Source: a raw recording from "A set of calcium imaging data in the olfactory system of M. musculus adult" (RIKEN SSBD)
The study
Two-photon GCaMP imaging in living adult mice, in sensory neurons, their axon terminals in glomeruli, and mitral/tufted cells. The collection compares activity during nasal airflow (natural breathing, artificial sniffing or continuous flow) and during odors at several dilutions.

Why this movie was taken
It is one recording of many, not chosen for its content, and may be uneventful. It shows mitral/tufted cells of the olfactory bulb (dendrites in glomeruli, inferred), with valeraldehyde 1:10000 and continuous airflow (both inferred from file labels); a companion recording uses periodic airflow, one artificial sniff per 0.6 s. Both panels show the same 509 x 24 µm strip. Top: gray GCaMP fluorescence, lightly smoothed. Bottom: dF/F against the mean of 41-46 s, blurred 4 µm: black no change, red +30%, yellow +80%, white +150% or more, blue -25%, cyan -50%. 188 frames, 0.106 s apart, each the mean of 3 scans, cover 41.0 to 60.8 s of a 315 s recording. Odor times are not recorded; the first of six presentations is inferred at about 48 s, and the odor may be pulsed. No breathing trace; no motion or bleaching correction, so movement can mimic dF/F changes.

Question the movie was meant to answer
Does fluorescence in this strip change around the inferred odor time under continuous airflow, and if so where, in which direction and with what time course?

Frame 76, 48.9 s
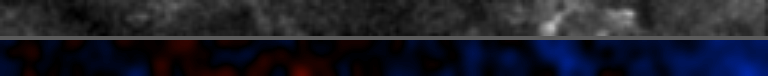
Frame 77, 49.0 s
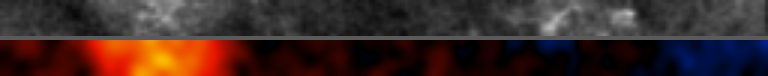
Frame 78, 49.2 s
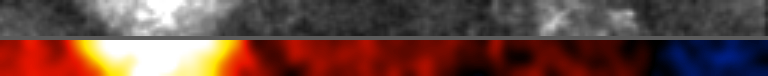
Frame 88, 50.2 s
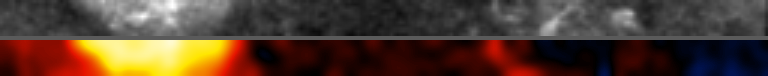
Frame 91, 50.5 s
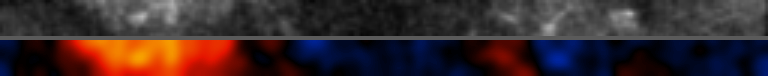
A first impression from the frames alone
Two-wave odor-time response under airflow labelled continuous. Frames: GCaMP in the responding zone steps to about 50% above reference at 49.0 s and reaches the top of the scale by 49.2 s. The unsaturated flanks, strip end, middle and oblique neurite then share two waves, near 49.4 and 49.9-50.0 s. No matching third wave follows. Knowledge: sniffing normally packages sensory input, and continuous flow should remove that packaging. Inference: odor pulses, residual breathing, or an onset-rebound cycle through periglomerular and granule inhibition could create the two packets. Scale saturation hides the modulation in the core.

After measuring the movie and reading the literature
Two odor waves probably reflect two odor pulses
Under airflow labelled steady, one odor response in a mouse's smell centre came in two waves about 0.6 seconds apart, the same spacing as artificial sniffs in the companion recording, most simply because the odor itself arrived as two pulses, although no odor trace was available to test this.

The decisive test cannot be run: there is no odor valve, airflow or breathing trace, and only one of six presentations is in the file. What follows is one event.

Seen: the odor response comes in two waves in 6 of 8 measured regions. The glomerulus peaks at 49.31 and 49.88 s with a 19% dip; its flanks, the strip end, the middle tissue and the oblique neurite follow within about a frame, and the curved process and far right end do not. The dip is 5 to 12 baseline standard deviations in five regions and 3.4 in the oblique neurite, whose interval is too noisy to fix. Gray pixels hardly clip, so the core is readable.

Displacement is at most 0.07 um, but image sharpness in the textured part falls by 1.5 to 3.8 SD during the response. A focus change or diffuse light may contribute; the drop is not two-peaked and would not explain a five-fold rise. Averaging three scans blurs timing. Scattered light may spread the waves, though modulation depth differs between regions.

In the companion recording air arrives as a sniff every 0.6 s, and its odor response also has two large waves. The plateau matches ours at r = 0.95 to 0.98 in 4 of 5 regions, and 0.47 in the oblique neurite. The whole-trace r of 0.99 proves little, since filling in the dip still gives 0.986. The companion cannot tell odor pulses from sniffs.

The airflow seems nearly steady: in five regions the 1.67 Hz baseline is 7 to 15 times weaker than in the companion. It is not proven flat. Three of 16 uncorrected tests find a faint component, with inconsistent phases, against 16 of 16 in the companion. Core and middle intervals fall just below 0.60 s.

Inferred: odor was probably delivered as two pulses near the sniff interval (about 70%), as the record allows. Residual breathing, valve flow puffs and an inhibitory rebound rhythm remain possible. Weak antiphase at the far end (r = -0.48) would suit inhibition, but is near noise and could equally follow an odor pulse.

Of the reader's three causes, pulses are favoured on timing and none is tested. The nearest paper opened, PMC9145232, already shows mitral and tufted cells following odor pulses at constant total flow; PMC3027679 finds no slow rhythm under continuous flow. The likely source paper was not available to read. Nothing new can be claimed from this presentation; the odor valve record and the other five would settle it.

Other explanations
1. Residual breathing carrying the odor (about 10%). Against: no consistent 1.67 Hz train before or after (13 of 16 tests at p > 0.05). Untested without a breathing trace.
2. Flow puffs from the odor valve (about 8%). Against: no positive waves at the flow-sensitive far end; odor inhibition (mean -13%) could mask them.
3. Onset-rebound network rhythm (about 7%). For: trough between waves; the far end is weakly antiphase to the core, r = -0.48 over 15 frames. Against: the interval matches the pump, and onset and offset are shared by regions of very different strength. No pharmacology here.
4. Motion, focus or processing artefact as sole cause (about 2%). Against: displacement at most 0.07 um; the sharpness drop is not two-peaked; a 5-fold rise is far larger than expected. Averaging three scans (about 28 Hz raw) blurs timing but would not readily create a 1.7 Hz pair; aliasing from near 7.7 Hz is possible in principle, though averaging and slow GCaMP attenuate it. The 20 s excerpt hides the other five presentations.
5. Scattered light or out-of-focus neuropil contributing outside the core (not exclusive). Dip depth differs (19% core, 57% end, 74% middle), so these are not scaled copies, but regional independence is not shown.
The remaining few percent is unassigned.

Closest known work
- PMC9145232 (opened, passages), nearest: M/T cells couple to odor pulses at 2 and 20 Hz while blank valves hold total flow constant. Same: following odor pulses without flow change. Differs: electrophysiology, natural breathing, longer trains.
- PMC3027679 (opened, passages): continuous nasal airflow induces no slow LFP rhythm in rats. Same: little rhythm under continuous flow. Differs: species and method.
- PMC7378796 (opened, passages): sniff-locking of sensory and M/T calcium signals; no two-pulse test.
- PMC8127944 (opened, passages): M/T calcium during natural plumes.
- Iwata et al. 2017: not opened.
Left as new: nothing that this one presentation can establish.

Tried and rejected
- Whole-trace correlation with the companion as evidence for two waves: rejected, since a dip-filled trace scores nearly as high (core 0.993 against 0.986, left flank 0.958 against 0.933).
- Hidden 1.67 Hz rhythm: 3 of 16 region-by-epoch tests at p < 0.05 uncorrected, phases inconsistent; the companion has 16 of 16 at p < 0.001, so the test can find it. A check ranked this amplitude high (88-99th percentile) in 4 of 5 pre-odor regions, so a faint rhythm is not ruled out.
- Middle region after odor: raised 1.67 Hz power, but peak near 1.25 Hz. No rhythm claimed.
- Focus: sharpness falls 1.5-3.8 SD through the response. My first report had not tested this.
- Far-end antiphase (r = -0.48 here, 0.03 in the companion): not claimed.
- Deconvolution with assumed tau 0.4 s shows two bursts, but it follows from the peaks and is not independent.
- Autocorrelation in the response window was uninformative.
- Movement code in a check failed; repeated in a check.

